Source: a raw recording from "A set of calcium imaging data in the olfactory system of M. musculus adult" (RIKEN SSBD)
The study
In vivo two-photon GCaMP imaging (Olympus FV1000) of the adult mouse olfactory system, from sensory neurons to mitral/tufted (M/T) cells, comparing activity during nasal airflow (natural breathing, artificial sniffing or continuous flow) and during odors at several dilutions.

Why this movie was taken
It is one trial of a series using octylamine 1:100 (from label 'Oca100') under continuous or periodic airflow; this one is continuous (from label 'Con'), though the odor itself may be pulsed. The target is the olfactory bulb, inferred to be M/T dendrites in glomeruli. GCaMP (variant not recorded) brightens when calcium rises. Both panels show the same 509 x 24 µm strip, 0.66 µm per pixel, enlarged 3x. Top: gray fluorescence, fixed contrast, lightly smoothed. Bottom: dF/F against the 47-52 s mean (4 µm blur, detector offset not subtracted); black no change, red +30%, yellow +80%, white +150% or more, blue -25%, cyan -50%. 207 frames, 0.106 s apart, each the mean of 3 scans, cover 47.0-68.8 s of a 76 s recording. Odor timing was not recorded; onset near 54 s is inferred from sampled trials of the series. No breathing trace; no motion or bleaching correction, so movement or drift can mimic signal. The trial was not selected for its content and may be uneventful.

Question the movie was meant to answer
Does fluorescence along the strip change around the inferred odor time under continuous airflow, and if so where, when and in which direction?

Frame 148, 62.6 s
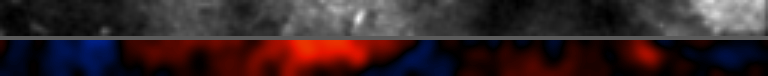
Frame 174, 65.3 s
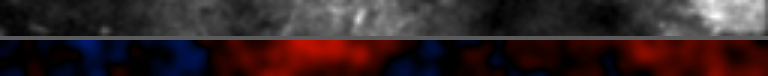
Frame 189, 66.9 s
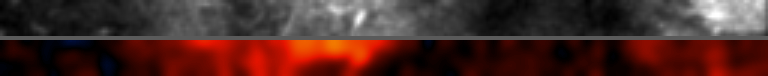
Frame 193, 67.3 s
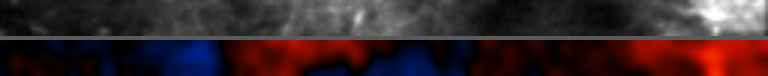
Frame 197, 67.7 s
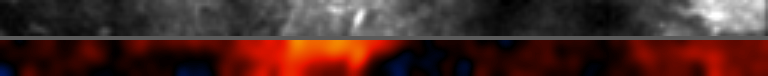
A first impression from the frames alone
Bursts of 40-50% appear seconds after the odor cycle stops, larger than anything before odor. The central glomerulus returns to baseline by 61.4 s, then steps up from 62.2 s and builds to irregular peaks of 40-50% by 66.9-67.7 s, against about 15% before odor. The brightest glomerulus also passes from undershoot to 10-23% above its mean by 66-68 s. A silent gap followed by growing activity is not simple odor clearance. It could be raised excitability, recovery of airflow drive beyond its old level, residual odor carried by breathing, or arousal. It recurs in the other octylamine trials.

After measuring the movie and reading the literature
Smell-center spot brightens again after odor ends
In 4 of 4 trials from one mouse smell-center field, a spot excited by an odor fell back to its resting brightness about a second after the odor's signal stopped, then brightened again over several seconds; the cause is untested.

No blank, clean-air or sensory-axon recording was available, so what follows is a well-repeated observation with an untested cause.

In 4 of 4 trials the central, odor-excited glomerulus falls to its resting level about a second after the odor signal stops and then brightens again: late means +27, +26, +39 and +42%. In the main trial it is -1±5% at 61-62.1 s, crosses its baseline range at 62.3 s and peaks at +45%, against +16% before odor. It is a raised level with larger irregular bursts on top. The brightest glomerulus undershoots in 4 of 4 and clearly overshoots in 3 of 4.

Processing did not make it. The rise is in the raw gray signal; lateral shift is far too small; static spots keep their fine structure while the central structure gains 46% or more; and the late pattern follows the odor pattern (r 0.86-0.94). Three-scan averaging is fast compared with the rise. The excerpt hides its end, but Oca_15, flat for 21 s before odor, is still near +57% at 70 s.

Some measurements cut the other way. Dim gaps between glomeruli also rise 22-30% in the continuous trials, although in main that is about a tenth of the central change in absolute units and subtracting it leaves the effect. The second glomerulus drifts up 14-17% in three trials.

The two periodic trials show how far the rise is tied to sniffing. During odor each unit of mean rise came with 0.50-0.56 units of extra sniff wave. Late, this was 0.06 in Oca_15 but 0.21 in Oca_16. The rise is mainly tonic in one trial and partly sniff-coupled in the other, where peak-to-trough grew (p=0.001). In the brightest glomerulus the wave stays below its pre-odor size in both.

I favour recovery with overshoot, or rebound (about 0.45). Odor held in mucus while sensory neurons recover is close behind (about 0.33). A scheduled flow change, breathing or arousal remain possible. The first reader was right that simple clearance fails; raised excitability is neither shown nor excluded.

The record has no paper text, and the probable source could not be read. The nearest paper opened, PMC13066794, reports seconds-long post-odor patterns in M/T glomeruli, but inverted, with excited glomeruli suppressed. What remains new is a delayed, same-sign re-rise in one glomerulus of one field, with one odor: a new case of a known kind.

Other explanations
1) Odor retained in mucus or tubing, acting as sensory neurons recover from adaptation (about 0.33). For: same pattern as the odor; amines may adsorb (established knowledge, not tested). Against: falls to baseline first and still high about 10 s after offset in Oca_15; odor drawn in by sniffs should restore large waves, and it does not in Oca_15, only partly in Oca_16. Tonic action from mucus survives.
2) Scheduled valve or flow change (about 0.08). For: common clock, dim gaps rise too. Against: airflow rhythm keeps its frequency.
3) Arousal, or the animal's own breathing (about 0.08). For: irregular bursts in both continuous trials, correlating 0.27-0.38 with the left region, second glomerulus and adjacent strip; offset responses from sniff bursts in PMC3610170. Against: similar time course in 4 of 4.
4) Motion, focus, bleaching or display (about 0.04). Against: static spots keep their fine structure (gain 0.91-0.99, r 0.98-0.99 late) while central gain is 1.46-1.91; shift test; flat 21-s baseline.
5) Raised excitability as gain on airflow input: not excluded as a contributor in Oca_16; not the main cause in Oca_15; opposite in the brightest glomerulus, whose late wave is below pre-odor in 2 of 2.

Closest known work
PMC13066794 (passages read; 2026), the nearest: awake mouse M/T glomerular dendrites have post-odor patterns lasting seconds. Same: structure, GCaMP, long aftereffect. Differs: their ON and OFF patterns are anticorrelated (median angle 123.8°), ON glomeruli suppressed afterwards; here one ON glomerulus is excited again after a gap. Theirs compares many glomeruli, mine is within one, so no direct contradiction; the brightest glomerulus's undershoot fits theirs. Left as new: same-sign, delayed re-rise in an ON glomerulus under imposed airflow.
PMC3578271 (passages read): juxtaglomerular OFF cells; rebound spiking after inhibition in 4/7 cells; 2% of responding glomerular regions OFF. No slow re-rise of an ON glomerulus in the passages read.
PMC8059884 (passages read): prolonged glutamate increases returning slowly after offset; decay, not fall then rise.
PMC3610170 (passages read): offset responses with sniff bursts.
PMC6397952 (passages read): concentration-decrement responses per sniff; faster.
PMC5719977: only methods returned; not compared.
Not opened: PMC3761593 (refused; recalled as the Patterson 2013 afterimage paper); Pirhayati 2024 (listed).

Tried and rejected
Lateral drift: periodic-trial offsets up to 0.5 px of the 3x image, and a 1-px shift changes the central ROI 0.6%. Duplicate frames, saturation. Focus change: static spots and adjacent strip keep fine structure. Out-of-focus haze: rise survives subtraction of the dim gap. Slow drift: Oca_15 flat before odor. Averaging: each frame is the mean of 3 scans (9.4 Hz), far faster than a rise over seconds and enough for 1.68 Hz waves, though it can blunt them equally before and after odor. Excerpting: the clip ends at 68.8 s, so main does not show the end of the rise; Oca_15 runs to 72.9 s and is still high. dF/F: the rise is present in raw gray values. Narrowed after checking: fully tonic rise in both periodic trials (now 1 of 2, other partial); brightest-glomerulus overshoot (3 of 4). Exponential fits poorly constrained, not used. Oca_12 refused.

